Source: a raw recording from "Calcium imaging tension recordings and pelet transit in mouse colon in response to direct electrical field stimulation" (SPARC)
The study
The collection was made to determine how direct electrical stimulation of the colon affects its motility, using calcium imaging of cholinergic neurons, nitrergic neurons and interstitial cells of Cajal, plus tension recording and pellet transit. Colons were excised from adult mice, flushed and perfused with oxygenated Krebs-Ringer solution at 35 degrees.

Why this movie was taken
It records the middle colon while the proximal colon is stimulated (20 Hz, 10 s). Cholinergic myenteric neurons express the calcium sensor GCaMP6f (ChAT-GCaMP6f; grey, brighter when calcium rises). Single widefield view, apparently 20x, gamma 0.8. There are 479 frames, each the mean of 5 raw frames, so about 0.3 s per frame and about 143 s in all if 0.060 in the name means seconds per raw frame. Averaging may blur brief events. The scale is uncertain and the stimulus onset is not given. Movement and bleaching are not corrected, so brightness can change with tissue movement or focus; one contrast setting is used throughout. The recording was not chosen for what it shows and may be uneventful.

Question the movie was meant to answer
Does calcium in cholinergic neurons of the middle colon, or the position of the tissue, change during the recording, and if so when and where?

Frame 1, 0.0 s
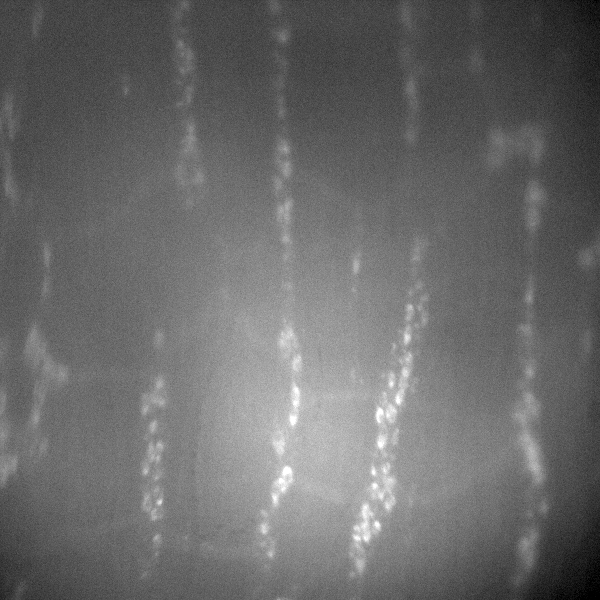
The cholinergic neurons of the middle colon sit in myenteric ganglia, the nerve network between the circular and longitudinal muscle layers. Here the ganglia form long, roughly parallel chains of cell bodies, and faint strands crossing between neighbouring chains are probably internodal bundles of axons. In mouse colon the ganglia are known to lie mostly around the circumference, so the gut's long axis probably runs across the chains, though the frame does not show which end is oral.

From other work, ChAT neurons include excitatory motor neurons, which release acetylcholine onto muscle and interstitial cells, as well as interneurons and intrinsic sensory neurons. Nitrergic neurons, unlabelled unless they also express ChAT, relax the muscle. Stimulating the proximal colon asks whether descending pathways, or a motor complex they trigger, recruit neurons here, and whether the wall then moves.

At this moment many somata are individually resolved in the lower central ganglia, some as bright rims around darker centres, as expected if GCaMP6f is largely excluded from nuclei. Ganglia toward the edges look dimmer and blurred, probably because the wall is curved and illumination uneven, so their dimness need not mean less calcium. One frame cannot separate resting calcium and sensor expression from firing; this is the reference for both activity and tissue position.

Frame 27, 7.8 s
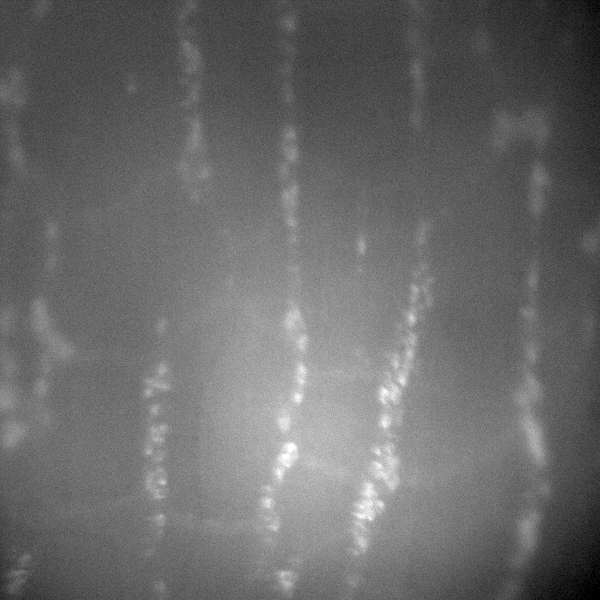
The middle colon wall is moving, and one small site in its cholinergic network probably fired. The ganglia slide back and forth mainly along their chains, probably around the circumference, reversing more than once. By now they sit clearly displaced from the start, while spacing between chains is nearly unchanged. In the central chain, cells at the leading end moved less than those at the other end, so it shortened by about 3%, as weak circular muscle contraction would do; wall tilt or bath flow remain possible.

From about 1.8 to 4.2 s, peaking near 2.4 s, one cell or tight cluster at the free end of the branched ganglion, on the outermost well-formed chain, brightened strongly; it was back near baseline by 5.1 s. The signal travelled with its ganglion while its neighbours stayed dim, which favours a calcium transient over a focus change. With stimulus onset unknown, it could be spontaneous or evoked.

Elsewhere no coordinated calcium rise appears; the smeared somata at 7.8 s probably reflect motion and focus, not altered firing.

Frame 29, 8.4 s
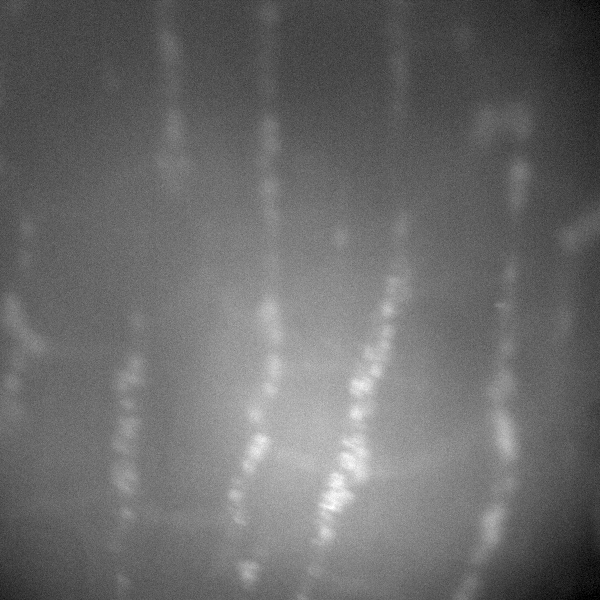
The middle colon wall has changed its direction of movement. The ganglia now slide across their chains, away from the side with the branched ganglion, probably along the gut's long axis, whereas earlier they moved mainly along the chains. All chains share the shift, already under way at 8.1 s and larger by 8.4 s. It grows along the chains and is almost twice as large at the end with the resolved somata, so this patch shears or turns slightly.

Chain spacing and chain length stay nearly constant, so there is no clear local shortening in either muscle direction. The patch is probably being carried by longitudinal muscle pulling from outside the field, though a local, uniform contraction too small to see, or drift of the preparation, could also fit.

No neuron shows a convincing calcium rise. The somata smear sideways and ganglia farther along the chains soften, as motion and defocus predict, so the movement has no visible cholinergic burst here, although brief or weak firing could be hidden.

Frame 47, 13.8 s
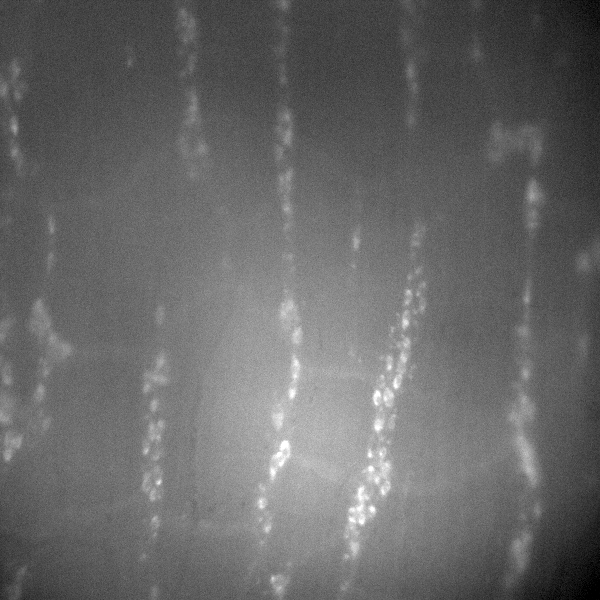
The middle colon wall is coming back from its earlier pull and settling. The shift across the chains reached its limit near 9.0 s and then reversed. The ganglia also slid along their chains, fastest between 9.3 and 10.2 s, until about 11.1 s, then slid partway back and slowed by 13.8 s. This reversal makes simple one-way drift less likely and fits a transient pull followed by recoil or relaxation, though pressure or flow in the bath could also do it.

Chain spacing is nearly unchanged. The central chain is 4 to 5% longer than at 8.4 s, while the outermost chain gains only 1 to 2%. Relaxing circular muscle, stronger on the central side, would do this; a change in wall tilt could contribute.

Somata reappear as bright rims around dark centres, so the wall has moved closer to focus, and their earlier softening was largely motion and defocus. The outermost chain was clearest near 11.1 s and then blurred again, so the wall is still tilting. No neuron shows a rise and fall separable from focus, so this movement has no visible cholinergic burst here.

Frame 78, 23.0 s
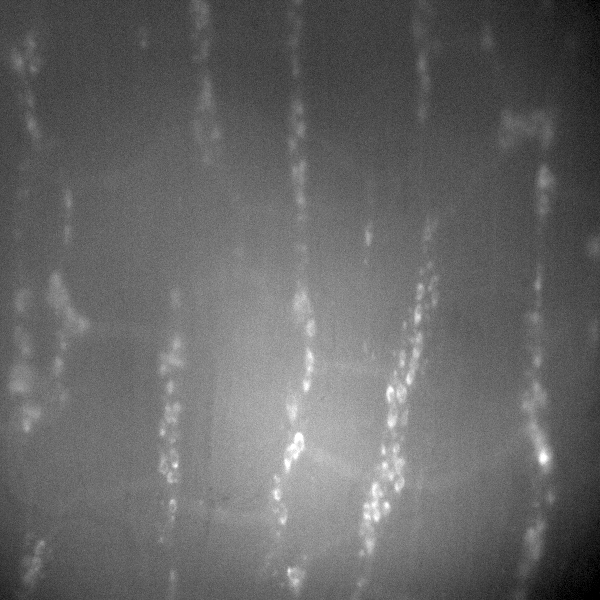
One small site in the cholinergic network probably becomes active late in this interval. At the tip of an elongated ganglion, on the outermost chain beside the most cell-rich ganglion, a soma-sized spot brightens by 21.5 s and is brighter still at 23.0 s. The rest of its ganglion does not brighten alongside it, favouring a local calcium rise in one neuron or tight cluster over a focus change. Its decay is not yet seen, so a tilt-related focus effect is not excluded. Whether it was evoked is unknown.

The wall is still moving. Ganglia slide back and forth along their chains, reversing sharply between 18.5 and 20.0 s, while a smaller shift across the chains mostly persists. Net sliding differs between chains, being greatest on the side farthest from the active site and least in the cell-rich chain, so neighbouring strips shear. Uneven circular muscle tone could do this, as could rolling of the preparation. No network-wide calcium rise accompanies it.

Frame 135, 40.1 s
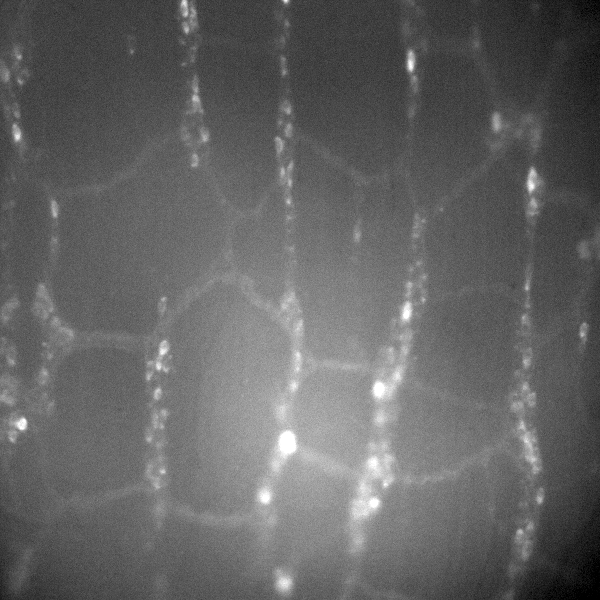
The cholinergic network across the whole field switches on together, probably in response to the stimulus. From about 37 s neurons brighten in every chain; 23 separate somata reach half their rise between 37.1 and 40.4 s, in no steady order across the field. All the visible internodal strands brighten too, by 1.4- to nearly 4-fold in the six measured, and they begin while nearby somata are still sharp, so calcium in axons explains them better than focus. Many neighbours stay unchanged, so recruitment is widespread but selective. Central ganglia blur and peripheral ones sharpen by 40.1 s, which makes exact amplitudes uncertain.

Sister recordings under this protocol, three of cholinergic and one of nitrergic neurons, rise at nearly the same clock time, 36.4 to 37.9 s. A spontaneous motor complex would hardly do that, so this onset probably marks the stimulus, perhaps carried here by descending axons. The wall's roughly 4 s sliding cycle then becomes much weaker, while all chains drift away from the outermost chain. Inhibitory motor neurons may be responsible: nitric oxide suppresses calcium signalling in interstitial cells of mouse proximal colon (PMC6416298).

Before this, activity was local. The site active at 23.0 s was dim by 25.7 s, another fired at 27.5 to 29.3 s near the branched ganglion, and a third in the next ganglion along the outermost chain at 32.9 to 35.3 s. Around 28 s the central chain shortened by about 7% and recovered by 31 s while the outermost chain did not, as brief, uneven circular contraction would do.

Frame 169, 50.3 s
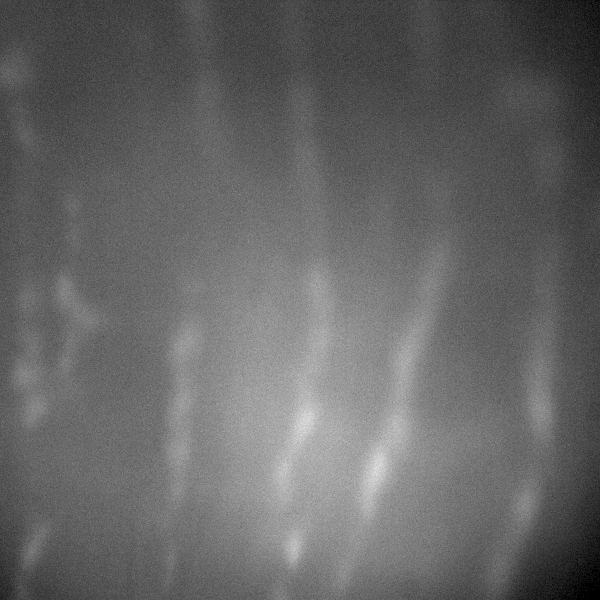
The cholinergic network stays active for about ten seconds in a nearly still wall, and then the wall makes its strongest movement so far. The recruited cells do not recover together. The brightest central-chain cluster returns to a rimmed look by 43.4 s as its ganglion sharpens, and many cells elsewhere fade by about 41 to 44 s. A central-chain neuron near its end with resolved somata and cell-rich-chain neurons stay bright until about 48.5 s, and another central-chain neuron joins only from 42.2 to 44.6 s. The internodal strands fade gradually toward their earlier level by about 48 s, as expected if axonal calcium is declining. The haze in the cell-rich ganglion cleared with refocusing, so that part was mostly blur.

Between about 38 and 48 s the ganglia slide along their chains at roughly a third of their earlier speed. Descending inhibition of the muscle would quiet it this way, although nitrergic neurons are not seen here. In a sister recording of interstitial cells, rhythmic calcium waves also weaken over these seconds.

From about 49.5 s the whole patch leaves the focal plane. The ganglia shift toward the outermost chain and slide along their chains, farther on that side, so the wall also shears. This begins about 12 s after recruitment began, near the end of the sustained activity; muscle released from inhibition or delayed excitatory drive could cause it. Sister recordings also show a large movement at roughly 50 to 56 s, which favours an evoked contraction over a chance knock. Defocus hides whether neurons fire during it.

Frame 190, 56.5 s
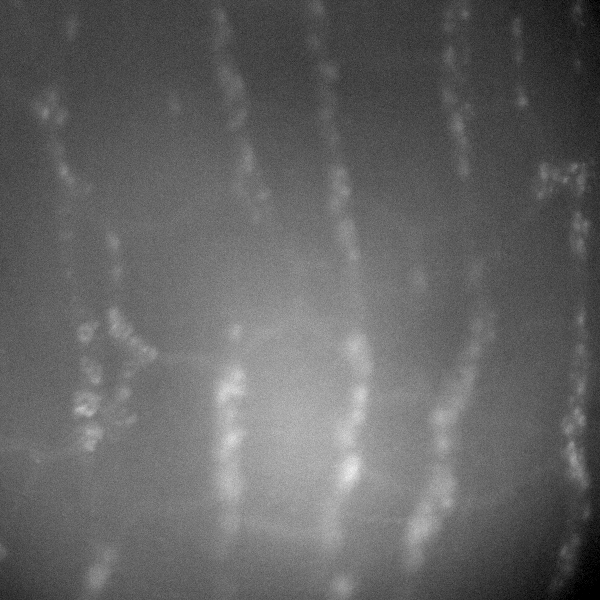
The middle colon wall contracts strongly along its length and around its circumference while its strips shear. The distance from the Y-shaped ganglion to the outermost chain falls by about 14% by 53.9 s, compared with just before the movement, and is still about 8% short at 56.5 s, so longitudinal muscle is probably shortening within the field and not just carrying it. At 53.3 s, with most chains back near focus, ganglia at the two ends of a chain also sit roughly a tenth closer together, as contracting circular muscle would leave them. Tilt could add to either figure, but it would not easily keep all chains near focus.

The ganglia slid one way along their chains until about 51.5 s, largely returned by 53.3 s, briefly reversed, then slid rapidly from 54.5 to 56.5 s. In that last slide, ganglia beyond the cell-rich chain moved nearly three times as far as the Y-shaped ganglion opposite, so neighbouring strips slid past each other. The whole patch also moved sideways toward the outermost chain until about 55.7 s, then began to return.

The field brightened by about 15% up to 51.5 s while cells were out of focus. Calcium spread through many neurons could do this, but so could the wall bunching up or changing depth. By 53.3 s the refocused somata and strands show no network-wide burst, and one tight central-chain cluster that looked bright at 54.4 s was already bright at 50.3 s.

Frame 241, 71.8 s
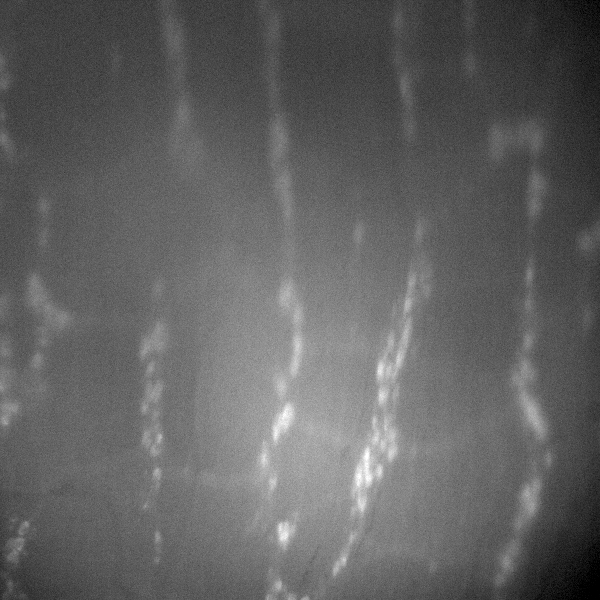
The middle colon wall relaxes along its length but stays rhythmically contracted around its circumference. The ganglia shift back toward the Y-shaped ganglion's side, mostly by 61.6 s, and the chains spread apart by roughly a tenth and stay so. This restores the spacing lost during the large movement, as relaxing longitudinal muscle would do. The central chain, in contrast, remains about 5 to 15% shorter than before that movement, tightening and easing about every 4 s once it can be followed reliably. Its two ends move by different amounts, which points to circular muscle shortening locally more than to the preparation simply being carried.

Sliding along the chains reverses with the same rhythm. It is fast enough near 59.2 s to streak the somata, most beyond the cell-rich chain, and streaks return at 71.8 s. Interstitial cells along the submucosal border of mouse colon fire at about 15 cycles per minute and pace muscle (PMC7806270), so they could set this beat.

The neurons show no convincing coordinated calcium burst. The cell-rich ganglion resolves into many bright somata because its center returns to focus while the flanks blur. The tight central-chain cluster stays bright throughout, so the candidate rise at 54.4 s was more likely steady brightness, from strong expression or sustained calcium. Brief firing could still be hidden by the motion.

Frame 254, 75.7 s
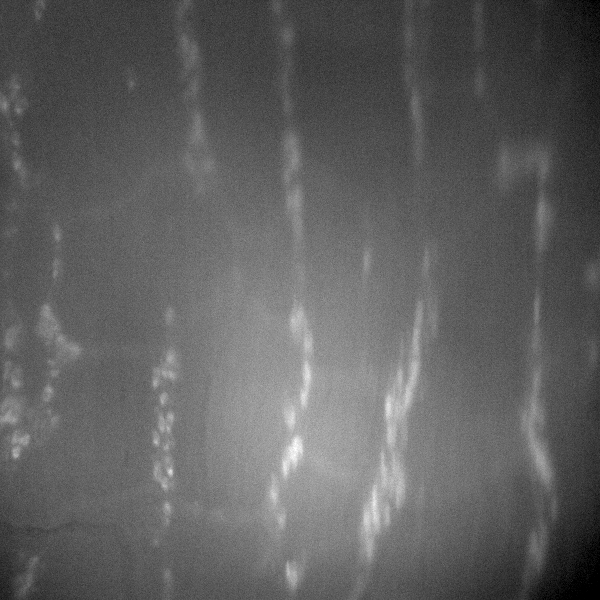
The middle colon wall rocks back and forth along its chains, probably around the circumference, in a cycle of about 4 s. The ganglia slide one way until about 73.0 s, pause, return partway by 75.1 s, then are driven the first way again at 75.7 s. The central chain itself lengthens by about 7% between 73.0 and 75.1 s and then begins to shorten again, so its two ends do not move together. In the last slide the cell-rich and outer chains streak while the elongated ganglion near the Y-shaped one barely moves and keeps distinct somata, so the strips still shear. A smaller shift away from the Y-shaped ganglion develops more gradually. Rhythmic circular muscle activity, perhaps paced by interstitial cells, explains the changing chain length better than perfusion or rocking of the preparation, though these could add to the sliding.

Cholinergic neurons show no clear coordinated calcium rise. Many somata sharpen at the 73.0 s turning point across several chains, as slower motion and better focus predict. The tight central cluster resolves by 75.1 s into bright rims around dark centres, supporting strong sensor expression or sustained calcium over a new burst.

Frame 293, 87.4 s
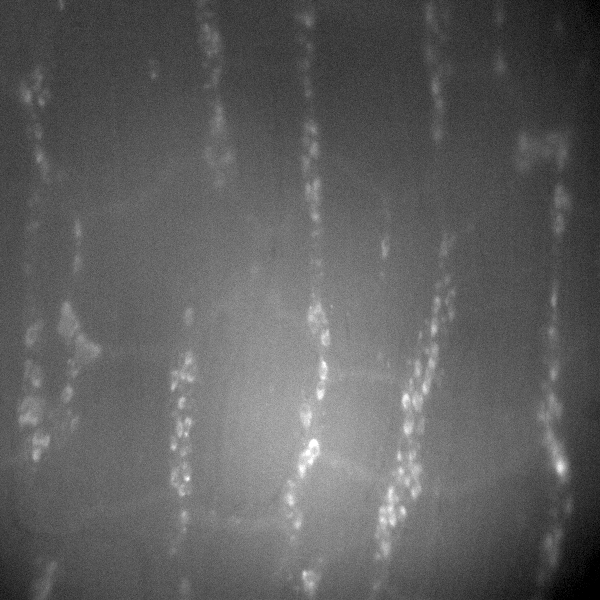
A neuron or tight cluster at the tip of the oblique ganglion on the outermost chain, beside the cell-rich one, probably begins firing late in this interval. It is unremarkable at 83.5 s, brighter by 85.6 s and brightest around 87.4 s, while the rest of its ganglion changes little. Shared focus would not readily do that, and the site has moved toward the dimmer field edge, though its decay is not yet seen. It seems to be the site active near 23 s, so the cell may fire repeatedly. No network-wide calcium rise joins it.

The wall keeps reversing along its chains about every 4 s, but the last swings are smaller than the one peaking near 81.4 s, and the cell-rich somata go from streaks to separate cells. The central chain meanwhile lengthens by about 5% and its rhythmic shortening becomes shallower, so the circular contraction that followed the large movement is probably relaxing. The patch also shifts toward the outermost chain, mostly by 81.4 s, with chain spacing nearly kept, as if carried by longitudinal pull or preparation drift.

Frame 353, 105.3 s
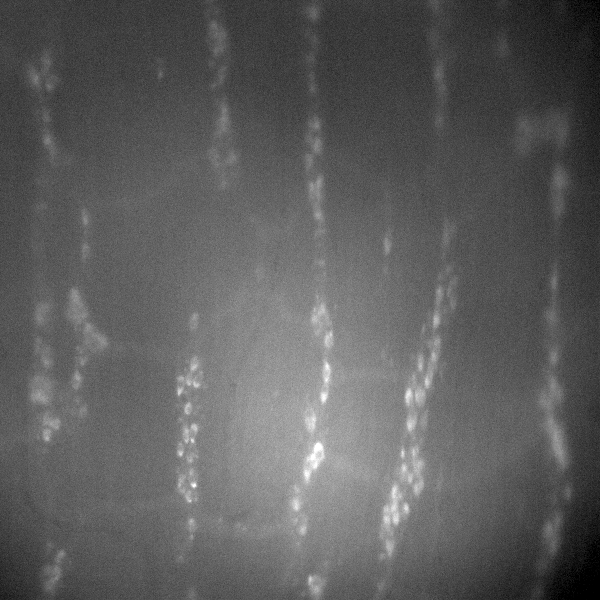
The neuron or tight cluster at the tip of the oblique outermost ganglion finishes its calcium transient: the bright site of 87.4 s is dim by 90.3 s while the rest of its ganglion stays comparably clear. That completes the rise and fall and strengthens the case for repeated firing at the site active near 23 s, and no other neurons visibly join in.

The wall's movement had not subsided as I suggested. At 96.3 s the outermost chain has slid far along its axis, the cell-rich chain about half as much and the central chain hardly at all, and this reverses by 99.3 s. Such graded shear suggests uneven circular muscle pull, though a local pressure or perfusion pulse could cause it.

By 105.3 s both flanking chains have slid opposite to the central chains, and total chain spacing has narrowed by 1–2%, from slight longitudinal shortening or altered curvature. The outermost chain blurs, but nothing suggests a coordinated cholinergic burst.

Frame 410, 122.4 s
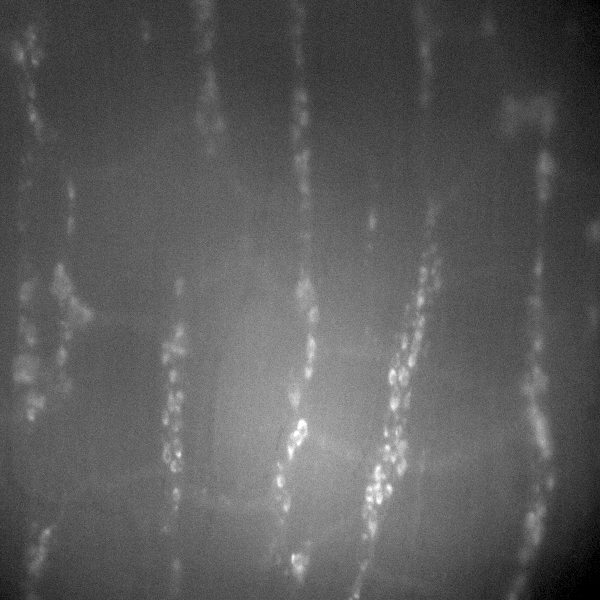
The middle colon wall keeps its steady rhythm of movement, while its cholinergic neurons stay near their earlier calcium levels. The ganglia swing back and forth along their chains about every 4 s, with turning points near 109, 113, 117 and 121 s in the central chain, on top of a slow net slide one way. Interstitial cells along the submucosal border of mouse colon fire at a similar rate, about 15 cycles per minute (PMC7806270), so myogenic pacing is a likely cause. At 108.3 s the outermost chain moves opposite to the central chain, so neighbouring strips still shear. By 122.4 s net sliding is much greater in the elongated ganglion than in the outermost chain, which moves least. The patch also shifts toward the Y-shaped ganglion's side, mostly late, with spacing nearly kept, as if carried by longitudinal pull or drift.

Cell-rich neurons show clearer rims while the elongated ganglion softens, indicating refocusing, and the tight central cluster simply stays bright. One bright site on the outermost chain at 119.7 s lies at the field edge, so sliding into view cannot be separated from firing. No coordinated calcium rise accompanies the movement.

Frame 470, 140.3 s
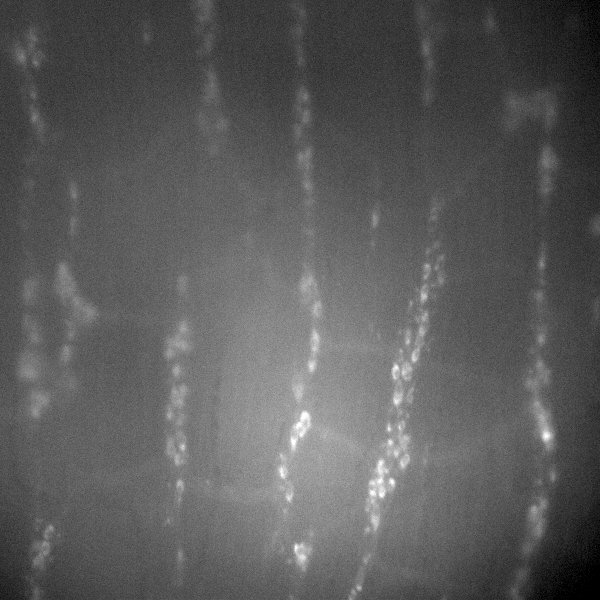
Several separate neurons or tight clusters fire in turn, with no network-wide recruitment like that near 40 s. A site on the chain at the field edge beyond the elongated ganglion brightens from 122.7 to 125.1 s and fades while the rest of its ganglion stays unchanged. A second, toward the far end of the central chain, is bright from 126.3 to 129.0 s; this spot also brightened during the recruitment near 40 s. The oblique outermost ganglion's recurrently active tip then brightens from about 138.2 s and is still clearly bright at 140.3 s. The rest of its ganglion changes little, so refocusing or sliding explains it poorly. Its decay is not yet seen, but a third rise at this site after those near 23 and 87 s strengthens the case for repeated, local firing, from intrinsic drive or recurrent synaptic input.

The wall keeps cycling along its chains about every 4 s, turning near 125, 129, 133 and 137 s. By 140.3 s the near end of the central chain has moved farther than its far end, a shortening of about 2%: weak circular contraction or changed tilt. These isolated signals show no consistent link to the cycling, so they probably do not drive it.

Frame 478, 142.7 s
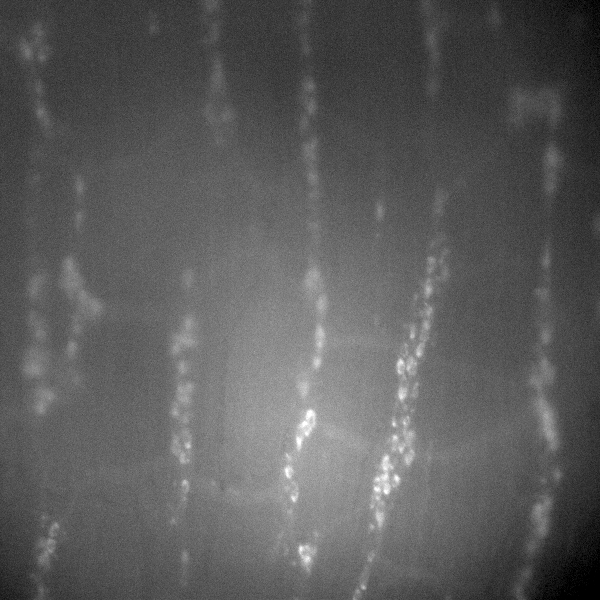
The recurrently active neuron or tight cluster at the tip of the oblique outermost ganglion completes its calcium transient. It stays bright at 140.6 s, fades by 141.2 s and blends into its ganglion by 142.7 s, while the ganglion around it remains visible. This confirms the third rise and fall near this site and favours intermittent local firing, although the trigger remains unknown. The tight central-chain cluster just stays bright, and no coordinated recruitment accompanies it.

The wall first drifts toward the outermost chain, mostly by 141.5 s, then slides back along its chains from about 141.2 s. The central chain's far end moves more than its near end, lengthening it by about 2% and undoing roughly the shortening noted at 140.3 s. Relaxing circular muscle would do this, as would a tilt change. The wall is still moving and firing is sparse, so the one recruitment that spread across the network remains that beginning near 37 s, which the sister recordings tie to the stimulus by its timing.

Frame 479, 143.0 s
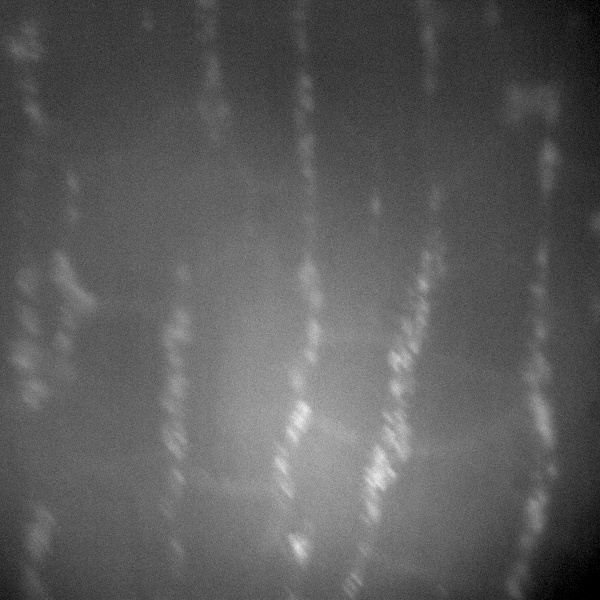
The middle colon wall makes a sudden oblique jerk. Within about 0.3 s all ganglia slide along their chains and also sideways, toward the Y-shaped ganglion's side, reversing the late drift toward the outermost chain. The somata were separate rims at 142.7 s and are now parallel slanted streaks aligned with this shift, so the wall moved fast during the averaging.

The sideways shift is about twice as large beyond the Y-shaped ganglion as at the outermost chain, widening total spacing by about 1%. Along the central chain it is greater at the end with resolved somata. A longitudinal pull from outside the field, combined with circular muscle activity, could do this; a pressure pulse or knock to the preparation fits too.

No cholinergic neuron shows a convincing calcium rise; dimming of the somata is expected from smearing. A spot brightening at the field edge beyond the outermost chain is probably sliding into view. The jerk therefore has no visible local cholinergic burst, though brief firing could be hidden.

